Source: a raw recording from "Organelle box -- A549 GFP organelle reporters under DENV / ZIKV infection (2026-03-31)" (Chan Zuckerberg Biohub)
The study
Live A549 human lung adenocarcinoma cells, each well carrying one GFP-tagged organelle marker, were filmed in 3D on a spinning-disk confocal under four conditions: two uninfected replicate wells, one infected with Dengue virus and one with Zika virus.

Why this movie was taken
It is one of 18 uninfected fields (wells A1 and B1) filmed with this marker, for comparison with 9 Dengue and 9 Zika fields; it was not chosen for what it shows. Left panel: GFP-SEC61B, marking the endoplasmic reticulum, as a maximum projection that may not span the whole cell depth, shown with gamma 0.7 and fixed contrast; the brightest parts can saturate. Right panel: one plane of label-free phase reconstructed from brightfield, same field. There are four frames, at 0, 6, 12 and 18 h after the first; 0.352 µm per pixel. Time zero is the start of filming, which for the infected wells was a few hours after virus was added. Cells can move, divide or detach unseen between frames. Bleaching, drift and focus are not corrected. There is no separate nuclear or membrane channel here.

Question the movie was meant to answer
Without virus, how do the number, shape and arrangement of the cells, and the level and distribution of the SEC61B signal, compare across 18 h?

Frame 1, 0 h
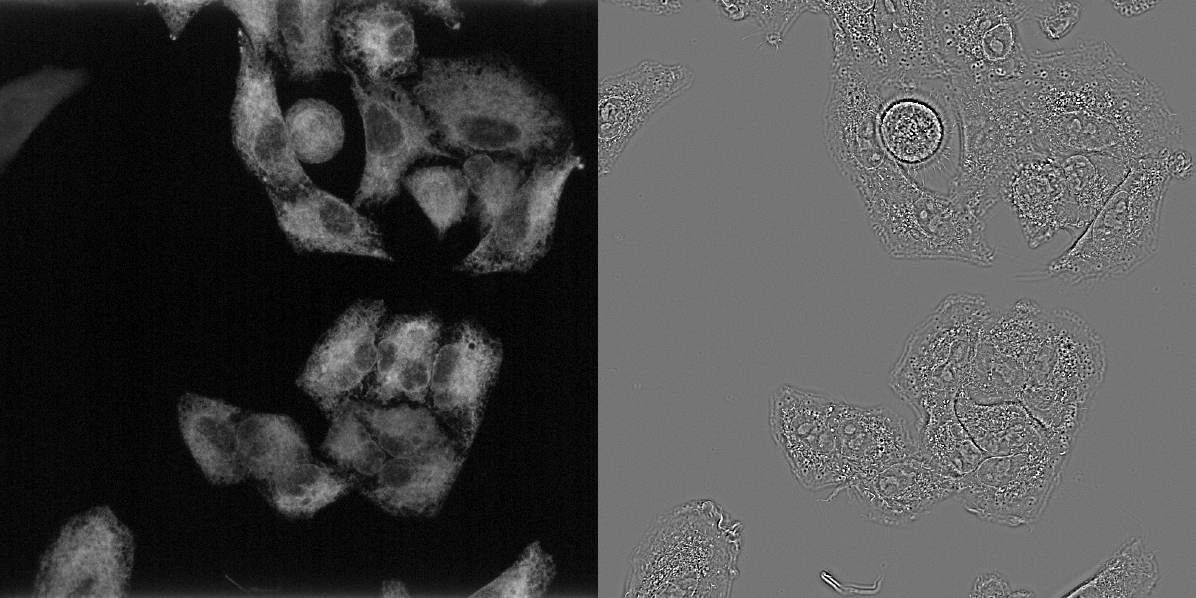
These A549 lung epithelial cells carry GFP on SEC61B, the tail-anchored beta subunit of the translocon, the channel through which new secretory and membrane proteins enter the endoplasmic reticulum. The marker therefore outlines one continuous membrane system: nuclear envelope, dense perinuclear ER and peripheral network. Dengue and Zika viruses are known to gather ER into perinuclear replication compartments [PMC10754076], so these uninfected cells show how much ER and cell arrangement change through growth, migration and division alone.

At the start, about 26 cells, counting those cut by the field's edge, form subconfluent islands with ample free substrate. Most are spread and have an ordinary interphase ER: SEC61B rims dark nuclei, is dense beside them and opens into a fine mesh toward the edge. Phase shows thin margins extending beyond the bright ER, so lamellae are probably ER-poor, although the projection may miss some depth. Signal differs between neighbours. One cell at the field's edge is two to four times dimmer than they are and shows neither nuclear rim nor mesh; its nucleus is about as bright as its cytoplasm. It probably carries little or no reporter, so its faint glow need not be ER.

One cell in the upper island is round, about 21 µm across and refractile, with ER signal throughout and no clear nuclear void. Fine retraction fibres run from it to the substrate it formerly covered. It is probably rounded for mitosis, but interphase cells losing adhesion also leave such fibres [PMC10165398], and without a chromatin marker detachment or death remains possible.

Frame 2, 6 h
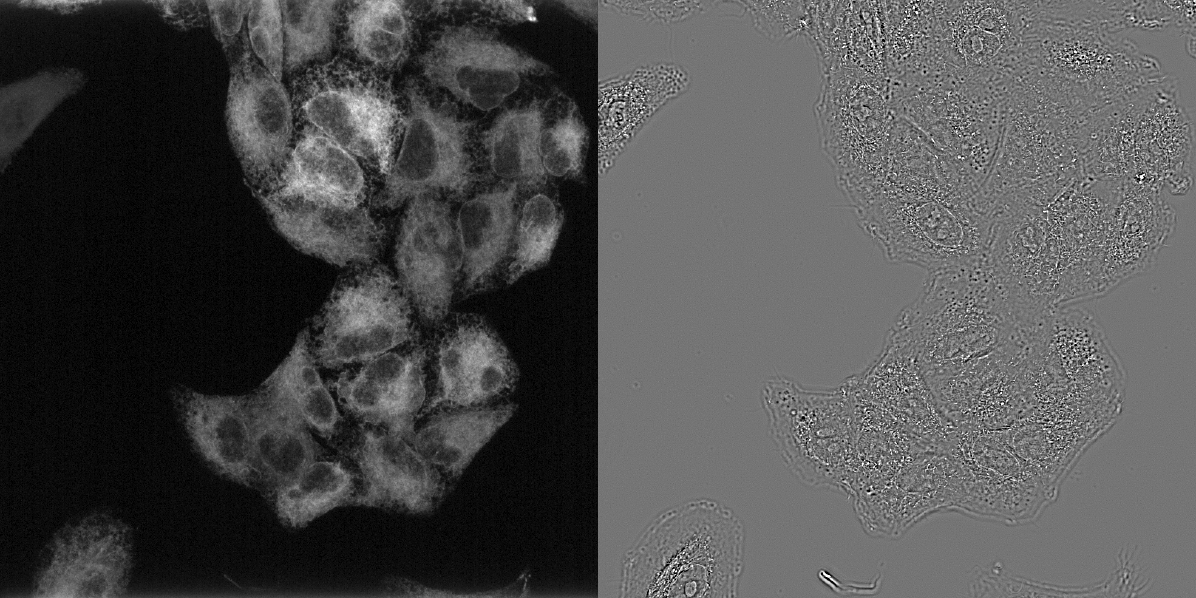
The rounded cell has probably completed mitosis and re-spread. Its refractile sphere is gone, and two bright cells now lie side by side in the space it occupied, enclosed by the same neighbours, each with a clear nuclear void and a straight border between them in phase. Their position is the best evidence that they are its daughters. Their matching SEC61B levels fit a shared parental ER, but both look brighter in projection than the sphere did, so brightness is weaker support. The division fell between frames, so their parentage is inferred. Their nuclear rims and perinuclear ER look fully interphase, as expected once the envelope has re-formed from ER membrane.

The upper and lower islands have joined as cells spread into the gap, and compact cells in the upper island have flattened, so their nuclei and peripheral ER mesh are easier to resolve. The upper island holds more cells, about 11 instead of 8 away from the top edge, through division, entry from outside the field, or both; the lower island still has about nine. A cell at the lower edge has largely left view. The dim cell stays dim and still shows no nuclear rim or mesh, which favours a lack of reporter over a passing shape effect.

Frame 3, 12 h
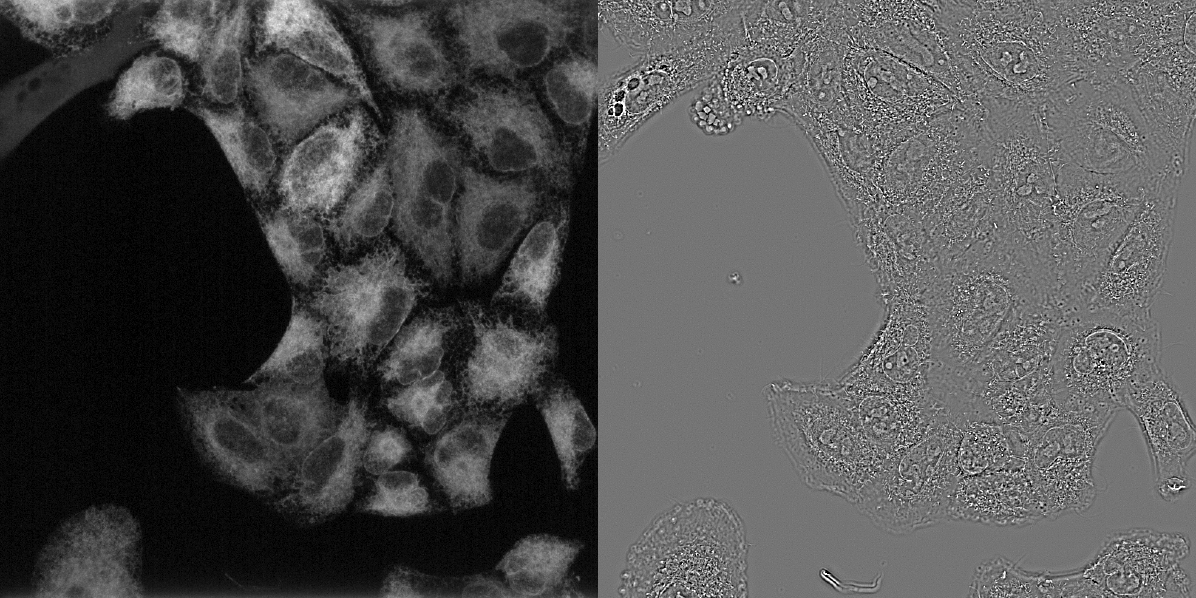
The two islands have become one broad sheet. Cells now number about 38, and the narrow waist between the islands is several cells wide. The free margin beside it has drawn into a smooth concave arc, probably because cell adhesion and cortical actomyosin put this edge under tension, as at concave edges of other epithelia [PMC12527913]; actin is not imaged here. The dim cell has stretched out to meet the sheet, bringing its nucleus farther into view. Its faint signal fills the cytoplasm smoothly, without rim or mesh, and is excluded from phase-visible vacuoles, as expected of autofluorescence or free fluorescent protein rather than ER.

Pairs of small, bright cells now abut in the lower island. They are possibly recent daughters, though crowding could also compact them and no division was caught. One nearby cell looks thick in phase, with dense ER over an indistinct nucleus. Yet it keeps its peripheral mesh, and phase shows a sharp, lobed outline, probably its intact nucleus, so mitotic entry is only a possibility.

Flatter cells keep clear nuclear rims and a dimmer, more spread network, probably because their ER is thinner. At the upper margin, a cluster of blebs lies against a compact bright cell whose nucleus is still clearly rimmed. The outer blebs contain almost no ER, so they may be that cell's own cortical blebs or adhering remains of another; death is not shown. I see no sheet-wide ER reorganisation.

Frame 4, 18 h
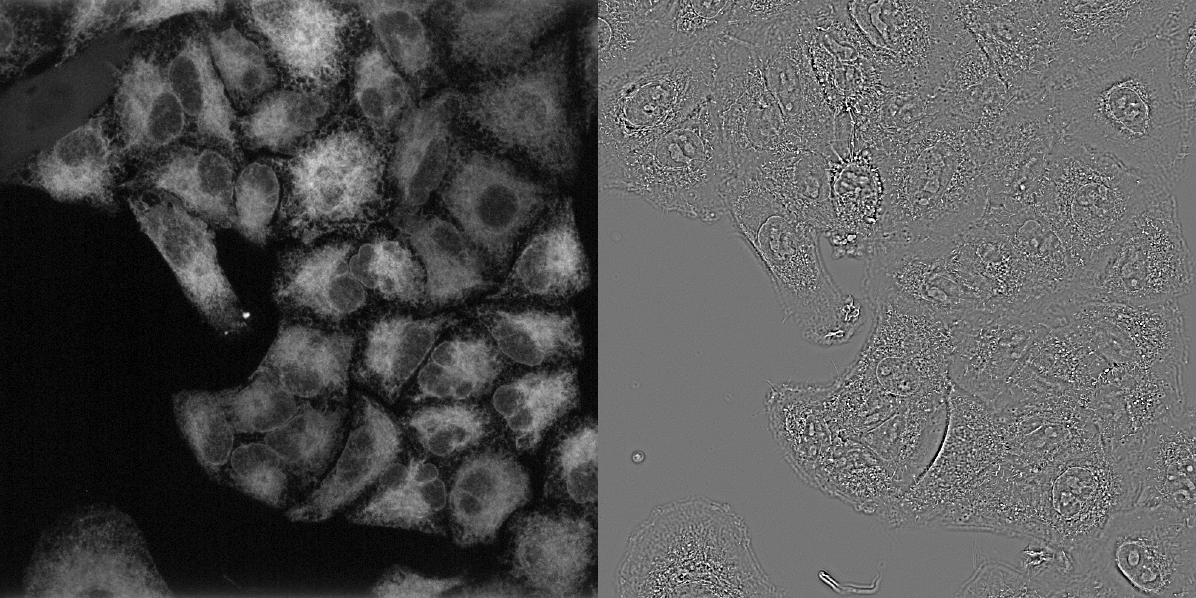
The sheet keeps gaining cells and spreading while its ER stays organised as before. Cells number about 43, and their combined cover has grown from roughly two thirds to four fifths of the field, so covered area per cell remains near 800 µm²: new cells occupy new ground rather than becoming smaller overall. In the lower part, medium-sized cells pack side by side and the notch in the margin has closed. Proliferation probably contributes, but cells also enter from outside the field. The thick cell I considered for mitosis can no longer be identified; compact cells occupy its area, so division is plausible but unproven.

The smooth arc has broken up. Upper-margin cells have advanced onto bare substrate, and one elongated cell reaches into the gap, so the edge is not simply held taut. Intense SEC61B puncta, the largest about 1.5 µm across, coincide with refractile material at this cell's tip; it may be debris the cell met or engulfed, or blebbing of its own. Just behind, a small oval cell with little peripheral mesh is strongly refractile but keeps a rimmed nucleus, so it may be rounding or dying.

Several nuclei appear lobed or accompanied by smaller ER-rimmed bodies, perhaps micronuclei; similar forms were present from the start. The dim cell remains dim and without ER pattern, with only small vacuoles still evident beside its nucleus. Rims and meshes persist, so crowding and motility alone cause large cell-to-cell variation without sheet-wide ER remodelling.

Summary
SEC61B, part of the ER's protein-entry channel, reports one continuous membrane system that A549 cells reshape as they spread, move and divide. At 0 h, separate islands contained mostly flat cells with ER-rimmed nuclei, dense perinuclear ER and a peripheral mesh, plus one rounded cell with retraction fibres. By 6 h that cell was gone and two bright neighbours lay in its place, probably its daughters with interphase ER restored, while the islands had joined through spreading. By 12 h they formed a broad sheet with a smooth concave edge, probably under tension from adhesion and actomyosin. By 18 h that arc had broken up as cells advanced, and medium-sized cells packed the lower sheet. Proliferation probably contributed, but cells also entered from outside the field, and no division was caught. Blebs against an otherwise intact cell at 12 h and a refractile oval cell at 18 h leave occasional death possible but unshown. Nuclear rims and meshes persisted in nearly every cell.

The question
The movie answers this partly. Cell number rises from about 26 to 31, 38 and 43 by hand count, including cut cells, and separate islands (0 h) merge (6 h) into a broad sheet (12 and 18 h). Cover rises from about 48 to 81% of the field, nearly in proportion, so area per cell stays near 800 µm²; compact pairs at 12 h are local, and broad cells remain. SEC61B keeps its nuclear rim, perinuclear mass and mesh in all four frames. Compact bright ER bodies hold under 0.5% of its signal throughout, as they do at the start of one Zika and one Dengue field compared, where they rise to roughly 11–14% by 12–18 h. Three other uninfected fields stay below 1%. Level varies strongly between cells; the median over ER-covered area falls by about 8%, too little to separate from bleaching, focus or thinning cells. Similar or smaller changes, up to about 11%, occur in those other fields. One field cannot separate division from immigration.

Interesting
1. One edge cell stays dim from 0 to 18 h with no nuclear rim or mesh, and its nucleus is nearly as bright as its cytoplasm. I favour a cell without the reporter, seen by autofluorescence, over a low expresser or one with little ER, with moderate confidence; free fluorescent protein is also possible. Two other uninfected fields contain similar cells, so such cells should be excluded from ER measurements. The vacuoles may be unrelated. Staining GFP and an endogenous ER protein, with an untransfected control, would decide.

2. Several cells have lobed nuclei or small ER-rimmed bodies beside the nucleus, clearest at 18 h but present from 0 h and in other uninfected fields. They may be micronuclei from chromosome missegregation, binucleation or nuclear folding. Confidence is low without DNA. Imaging DNA and lamin every few minutes through mitosis would test this.

3. An elongated cell reaching into the gap at 18 h carries intense SEC61B puncta at its tip, coinciding with refractile material. Bright puncta also mark a few cell tips or margins at 0 and 6 h, so this is not a late change. They could be debris from a neighbour, engulfed ER, or the cell's own blebs or retracting membrane. Their presence is clear, their origin uncertain. Mixing differently tagged cells would reveal the source; membrane, LAMP1 and annexin V labels would separate engulfment from blebbing.

